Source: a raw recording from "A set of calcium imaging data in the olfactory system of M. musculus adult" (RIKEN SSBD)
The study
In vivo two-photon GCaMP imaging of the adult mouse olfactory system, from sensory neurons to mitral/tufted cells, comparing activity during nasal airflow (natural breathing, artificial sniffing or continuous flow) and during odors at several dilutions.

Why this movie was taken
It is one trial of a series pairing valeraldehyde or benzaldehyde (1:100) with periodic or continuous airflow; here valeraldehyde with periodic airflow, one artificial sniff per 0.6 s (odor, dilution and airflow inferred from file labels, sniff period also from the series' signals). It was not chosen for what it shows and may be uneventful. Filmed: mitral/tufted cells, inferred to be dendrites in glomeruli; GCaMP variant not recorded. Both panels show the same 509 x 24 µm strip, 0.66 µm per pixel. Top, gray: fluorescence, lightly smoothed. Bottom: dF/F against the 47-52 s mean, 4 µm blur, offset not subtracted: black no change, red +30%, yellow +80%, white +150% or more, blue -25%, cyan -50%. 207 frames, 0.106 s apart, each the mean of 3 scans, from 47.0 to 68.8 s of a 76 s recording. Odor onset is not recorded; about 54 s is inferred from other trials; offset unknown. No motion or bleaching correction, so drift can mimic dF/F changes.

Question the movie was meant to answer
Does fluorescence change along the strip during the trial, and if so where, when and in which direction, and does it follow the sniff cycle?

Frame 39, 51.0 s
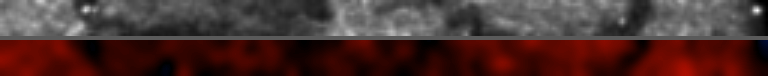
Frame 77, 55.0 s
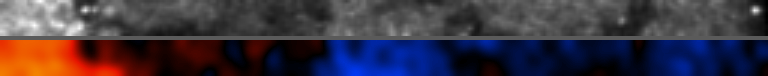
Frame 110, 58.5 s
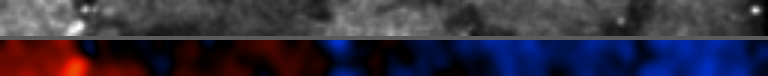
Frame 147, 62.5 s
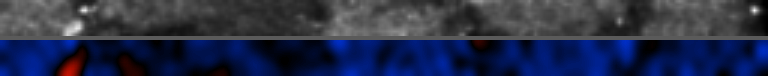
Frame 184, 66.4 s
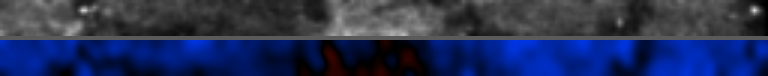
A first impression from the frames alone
The glomerulus that leads the airflow cycle is the one that loses its rhythm during odor. Before odor the mid-strip tufts refill first in each cycle examined. On the first odor sniff they skip their peak, they join the broad rise at 55.7 s, and from about 57 to 60.7 s their modulation falls to roughly a quarter while their mean stays near baseline. Both peaks and troughs flatten, so simple peak suppression does not explain it. Odor-evoked input arriving out of phase with airflow-evoked input could fill the troughs and cancel the rhythm; lateral inhibition or an odor effect on the receptors' airflow response are alternatives. In the companion continuous-airflow trial this patch rises with the same odor, which fits the phase-cancellation idea (inference).

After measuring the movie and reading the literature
Odor nearly erases one glomerulus's airflow rhythm
In one patch of the mouse smell centre that pulses with every puff of air, odor nearly erases or reverses the pulse, and separate trials suggest, without proving it, that the odor drives the patch about half a cycle out of step while its response to air weakens.

What is seen. Mitral and tufted dendrites here pulse with each artificial sniff before odor. The mid-strip glomerulus peaks first in 4 of 4 periodic trials, 30-104 ms ahead of the other regions. During odor its rhythm collapses in 4 of 4: to 0.20 and 0.19 of its former size with valeraldehyde, 0.45 and 0.21 with benzaldehyde. Sham windows stay at 0.72-1.03. With valeraldehyde the mean stays near baseline; with benzaldehyde it falls (-0.18, -0.31). The loss is present in small pixel blocks, and is not explained by drift, saturation, repeated frames or scan averaging. Other glomeruli weaken too, less strongly. The skipped first sniff occurs in 2 of 2 valeraldehyde and 0 of 2 benzaldehyde trials, and is partly shared with the right-hand glomerulus.

What is not tested. The cause. No sensory-input imaging, no varied odor phase and no recorded flow are available, and everything comes from one glomerulus with one odor-only trial per odor.

What the odor-only trials suggest. Under continuous airflow both odors excite this glomerulus. Valeraldehyde's pulse falls roughly half a cycle from the airflow peak, 253-297 ms of 600 under nearly every alignment tried. With benzaldehyde the remaining rhythm is inverted in 2 of 2 trials. So an opposite-phase odor drive is likely. Its modulation with valeraldehyde is only 0.108, too little to cancel 0.285 alone, so the airflow response must also fall. Gains taken from the other four regions predict 0.060 and 0.057 where 0.058 was seen; the wrong odor predicts 0.29-0.31.

What went against it. The match is fragile: omitting one region moves it between 0.026 and 0.134. Simply cutting this glomerulus's own airflow response to about 0.15 fits valeraldehyde nearly as well. With benzaldehyde the sum gets the amplitude wrong in both trials, does worse than assuming no airflow response in 8 of 10 fits, and the alignment is ambiguous. The second harmonic is too small. A neat angle match in a check is not independent evidence, because any near-total loss produces it.

Verdict. The observation is confirmed. Phase cancellation alone is unlikely (5%); opposite-phase drive plus reduced airflow response is the best account (50%), with selective loss of the airflow response close behind (40%). The traces dip just before odor onset in the continuous trials, so a real flow change may contribute.

Prior work. The likely source, Iwata et al. 2017, could not be opened; odor phase shifts on an airflow rhythm are its stated theme. The nearest paper read shows glutamate input losing sniff coherence at higher odor concentration (PMC8059884). What may be new is the comparison of air-only and odor-only responses in one glomerulus.

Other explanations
1. Loss of mid's airflow response by inhibition, receptor antagonism or adaptation, with little or no cancellation: about 40%. For: fits valeraldehyde nearly as well (error 0.044, 0.031), matches low second harmonic and fading over 2-4 s. Against: does not give the 47-80 ms residual shift with valeraldehyde (2 of 2) or inversion with benzaldehyde (2 of 2) unless odor drive is added.

2. Pure cancellation with airflow response unchanged: about 5%. Valeraldehyde's own modulation (0.108) is too small against 0.285.

3. Odor valve alters the airflow itself: about 30% as a contributor, 5% as sole cause (overlaps the others). For: dip in the continuous traces just before onset, and weakening of ROIs 4 and R. Against as sole cause: in 143 mid falls to 0.20 while 4 holds 0.68 and phase shifts differ between ROIs.

4. Indicator saturation, motion, focus or bleaching: under 3% together. Mean is not raised in the flat period, drift correction changes nothing, and the rhythm returns to 0.76 (valeraldehyde) or 0.87-0.95 (benzaldehyde).

5. Averaging or excerpting: unlikely. Each frame averages 3 scans (0.106 s), which dampens a 0.6 s rhythm by only about 5% (calculation) and equally before and during odor; 5.7 samples per cycle cannot alias it away; 6x7 px blocks show the same loss. The 47-69 s excerpt contains baseline, odor and recovery.

Presynaptic versus postsynaptic origin is untested.

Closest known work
Nearest paper opened: PMC8059884 (passages): glutamate input to M/T tufts loses inhalation coherence as odor concentration rises (0.86 to 0.56), and M/T suppression usually accompanies glutamate suppression. Same: odor can weaken sniff modulation. Left as new: an existing odor-free airflow rhythm is lost or inverted, compared with odor-only trials of the same glomerulus.
- Iwata et al. 2017 (no PMC id; NOT opened): same data and paradigm, odor phase shift is its theme; it may contain this.
- PMC7378796 (passages): sniff-locked GCaMP signals and odor-evoked phase shifts in putative mitral cells; no sum of airflow-only and odor-only responses in the passages read.
- PMC3027679 (passages): airflow alone entrains M/T cells in rat; no cancellation in the passages read.
- PMC6597857 (passages): clean-air responses rare, inhalation-linked suppression infrequent; no interaction test in the passages read.
- PMC12506969 (passages): behavioural odor-airflow combination, helpful rather than cancelling.
- PMC7335155 (passages): antagonism between odorants in OSNs; a possible analogue of the gain loss.
- PMC13116878 (passages): airflow drives basal glomerular activity; cites Iwata.
- PMC8578712 (opened): no relevant passage found.

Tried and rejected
- Unit-gain linear sum: rejected for valeraldehyde, 2 of 2.
- "Needed vector" angle match as evidence: withdrawn, since near-total loss by any cause gives it (reasoning on). In ROIs 4 and R the needed and odor-only angles disagree by about 110-200 ms, so the sum without gain loss fails there.
- Common gain loss without odor drive: larger error than the sum in 19 of 20 trial-by-ROI-choice fits (exception: 142 without ROI 4, 0.047 vs 0.053). But this shares the fitted gain; a gain free for mid alone is not rejected for valeraldehyde.
- Wrong-odor control: valeraldehyde predictions fail as they should (0.29-0.31). For benzaldehyde the wrong odor predicts near-correct amplitude (0.107 vs 0.124; 0.093 vs 0.071) but wrong phase.
- Benzaldehyde amplitude by the sum: failed (0.020 vs 0.124; 0.039 vs 0.071).
- Drift, saturation, duplicates, sub-region averaging: excluded.
- Skipped first sniff as mid-specific: only partly, and absent with benzaldehyde.

